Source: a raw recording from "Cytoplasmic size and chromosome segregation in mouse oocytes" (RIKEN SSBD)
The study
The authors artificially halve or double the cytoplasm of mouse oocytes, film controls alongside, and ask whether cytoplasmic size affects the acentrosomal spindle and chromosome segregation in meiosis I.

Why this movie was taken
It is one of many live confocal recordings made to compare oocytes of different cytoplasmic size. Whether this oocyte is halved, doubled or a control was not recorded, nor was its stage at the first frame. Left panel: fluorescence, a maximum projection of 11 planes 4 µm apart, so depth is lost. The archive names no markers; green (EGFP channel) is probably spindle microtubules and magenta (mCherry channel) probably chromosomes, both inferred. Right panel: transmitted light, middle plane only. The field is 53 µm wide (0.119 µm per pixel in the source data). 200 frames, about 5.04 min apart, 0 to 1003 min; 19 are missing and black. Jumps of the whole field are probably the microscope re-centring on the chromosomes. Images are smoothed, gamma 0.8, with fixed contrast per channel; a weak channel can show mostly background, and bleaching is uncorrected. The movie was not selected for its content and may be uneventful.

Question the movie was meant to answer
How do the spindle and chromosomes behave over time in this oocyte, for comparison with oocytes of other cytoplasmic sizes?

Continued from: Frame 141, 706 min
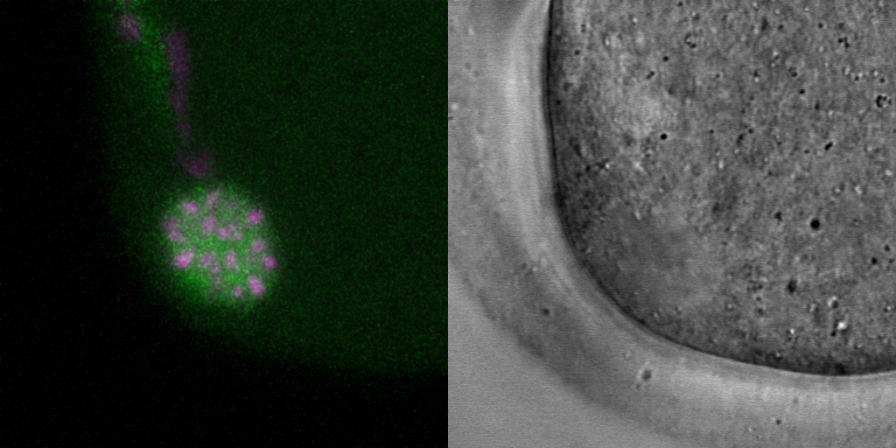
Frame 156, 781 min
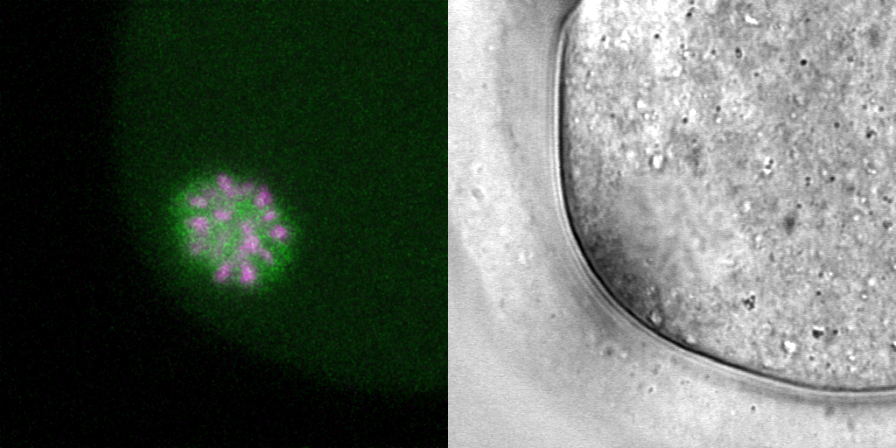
The oocyte is holding its second meiotic spindle, probably at or near metaphase II, with no sign of anaphase about 4.3 h after anaphase I onset. The presumed chromosomes keep a rounded array about 12–13 µm across, with roughly 17–20 resolvable clumps that shift only locally. Several at the rim point outward by 781 min, as in an end-on rosette. Presumed microtubules still surround them, slightly offset to one side, and the spindle remains about 3–4 µm from the cortex. Mature mouse eggs are known to arrest here, with Emi2 restraining APC/C until fertilization, but arrest itself is not reported in this movie.

From 731 min, transmitted light shows the chromosomes as dark spots in a granule-poor zone, so the plate now lies in the middle plane. The polar-body chromatin fades by 716 min and is gone from view by 731 min, probably because it left the imaged depth rather than degraded. This separation in depth supports the polar body lying over or under the oocyte and makes chromatin re-entry less likely.

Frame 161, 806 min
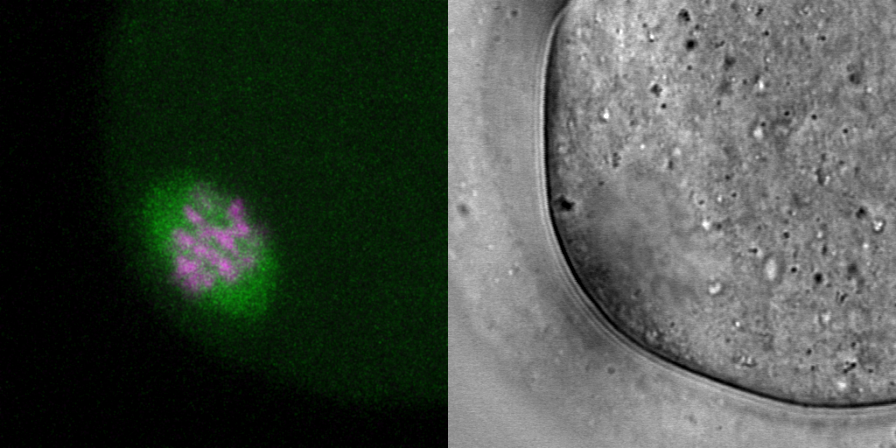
The oocyte keeps its second meiotic spindle at or near metaphase II, but the spindle is turning from an end-on toward a side view. At 781 min the presumed microtubules formed a round disc; from 791–796 min they extend beyond the chromosomes on two opposite sides. By 806 min they form a bipolar body about 20 µm long with two chromosome-free caps. The chromosome array keeps its roughly 12–13 µm breadth across this axis but narrows to about 8–9 µm along it, as expected of a plate tipping toward edge-on. This supports the earlier reading of an end-on rosette.

The spindle axis runs roughly parallel to the nearby cortex, with a gap of about 4–5 µm, little changed. The spindle may have rotated within the cell, or the whole oocyte may have rolled, which the almost unchanged margin cannot exclude.

Chromosomes are drawn out along the axis, perhaps by opposing pull on sister chromatids, but they remain one central group, so anaphase II is not evident.

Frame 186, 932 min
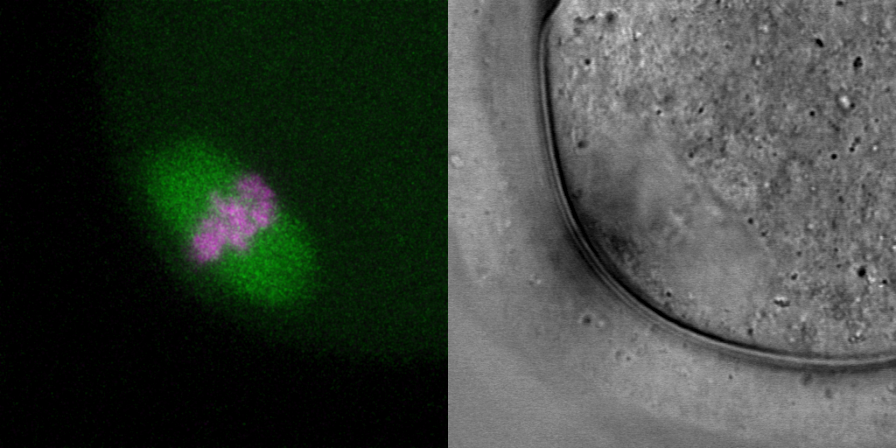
The oocyte now shows a bipolar second meiotic spindle with a tight, aligned plate, consistent with the metaphase II arrest of an unfertilized egg. The presumed chromosomes still span 12–13 µm across the spindle, but their extent along the axis falls from 8–9 µm to about 5–6 µm. Most of this occurs between 867 and 892 min. They loosen slightly at 912 min and tighten again by 932 min. The presumed microtubule body lengthens from about 20 to 25–26 µm, mostly by 892 min, leaving two similar chromosome-free caps. Rotation into a side view probably explains most of this and supports the earlier end-on reading, although final congression or real spindle growth may contribute.

In transmitted light, granules outline an increasingly distinct clear zone around the spindle, probably because dense microtubules exclude organelles. The spindle stays parallel to the cortex, roughly 5 µm away, perhaps held by actin. No sister sets have separated nearly seven hours after anaphase I began, so continued restraint of APC/C, probably by Emi2, is likely but not measured.

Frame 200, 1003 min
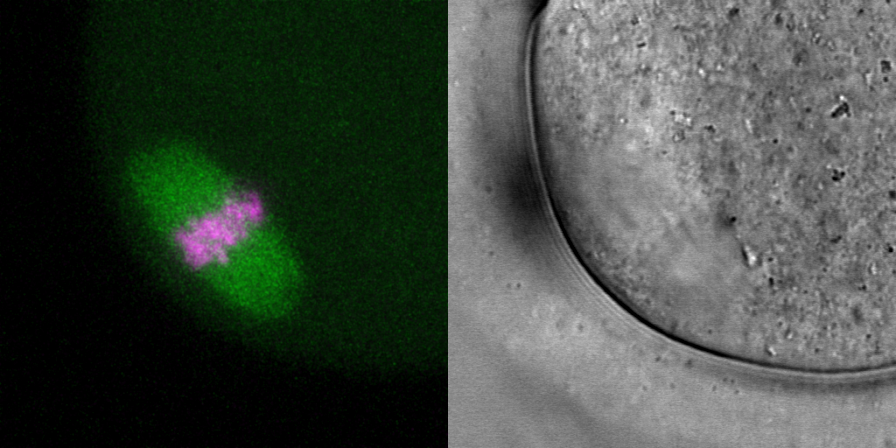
The oocyte is holding metaphase II to the end of the movie, eight hours after anaphase I began, as expected of an unfertilized egg whose APC/C is kept in check, probably by Emi2. The presumed chromosomes reach a tight band about 4 µm thick by 943 min, then fluctuate between roughly 4 and 6 µm without a trend while the plate stays 11–12 µm broad. Sister kinetochores are probably under balanced opposing pull, since no two sets part. The presumed microtubule spindle keeps two similar caps, a length near 26 µm and a gap of 4–5 µm to the cortex, so it neither elongates nor turns a pole toward the membrane.

A diffuse dark shadow beside the spindle drifts several micrometres along and outside the oocyte margin. It may be the out-of-focus polar body, but no outline confirms that.

The margin fits a circle of about 62–66 µm but is flattened on one side, so it neither supports nor rules out a halved oocyte, especially as this plane may miss the equator.

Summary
This mouse oocyte went from prophase arrest to a metaphase II hold. At 0 min chromatin surrounded the nucleolus inside an intact-looking germinal vesicle, which broke down between 20 and 30 min, presumably as Cdk1 activity rose. Without centrioles, presumed microtubules formed a rod across the condensing chromosomes (40–55 min), rounded into a mass by 66 min and elongated into a blunt barrel by 81 min, before any plate existed. Bivalents then congressed with reversals, forming a near-complete plate by 257 min and again by 343 min, while the spindle tilted and turned. Homologs probably began parting near 524 min, just after the spindle closed its gap to the cortex, and were clearly two sets by 529 min. The midzone narrowed from 544 min to a faint trace by 620 min as the first polar body formed. The retained chromosomes opened into pieces from 610 min without visible nuclear re-formation, acquired a second spindle by 635–675 min, and showed a tight, bipolar plate from 892 to 1003 min, probably held by Emi2.

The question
The movie answers partly. It clearly shows the order of events: early elongation (66–96 min), slow reversible congression (146–343 min), anaphase I (524–544 min), about 8.3 h after breakdown, polar body constriction (544–620 min) and a stable metaphase II spindle (892–1003 min). The first spindle stayed bipolar, roughly 26–33 µm long in side views. A trailing patch at 529 min joined the outer set by 534–539 min, so no lasting segregation error was seen, but the projection prevents counting chromosomes reliably. The comparison with other cytoplasmic sizes cannot be made: the cell's class is unrecorded, and margin fits of about 58–71 µm, mostly 62–66, do not settle it. Three companion recordings, also unclassed, mostly fit 53–61 µm and showed separated homologs about 7, 8 and 12.5–13 h after breakdown, so this oocyte looks somewhat larger and its timing falls within their range.

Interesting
1. The second spindle is narrower than the first but nearly as long: about 29 by 17 µm at 262 min, and about 26 by 12 µm at 1003 min. Chromosome content may influence width more than length. Confidence is low to moderate because tilt affects both. Three-dimensional measurements across chromosome numbers and cytoplasmic volumes would test it.

2. The spindle approached the cortex broadside and gradually, from a gap of 11–13 µm at 141–171 min to about 7 µm at 262 min and about 4 µm by 494 min, then touched it in projection by 514–524 min and divided perpendicular to it. In other mouse oocytes a second, actin-driven push follows anaphase onset (PMC6168559), so the last step here may be that push, a rotation, or both. Confidence is moderate for the sequence, low for the cause, because the oocyte may have rolled. Imaging actin, Cdk1 activity and the membrane in 3D, with acute actin inhibition, would distinguish these.

3. Polar-body chromatin stretched to nearly 30 µm by 691 min while the oocyte's chromosomes stayed compact. The polar body may have flattened against the oocyte, or its chromatin may be decondensing or degenerating. Stretching is fairly certain, its cause is not. Membrane, lamin and viability markers would help.

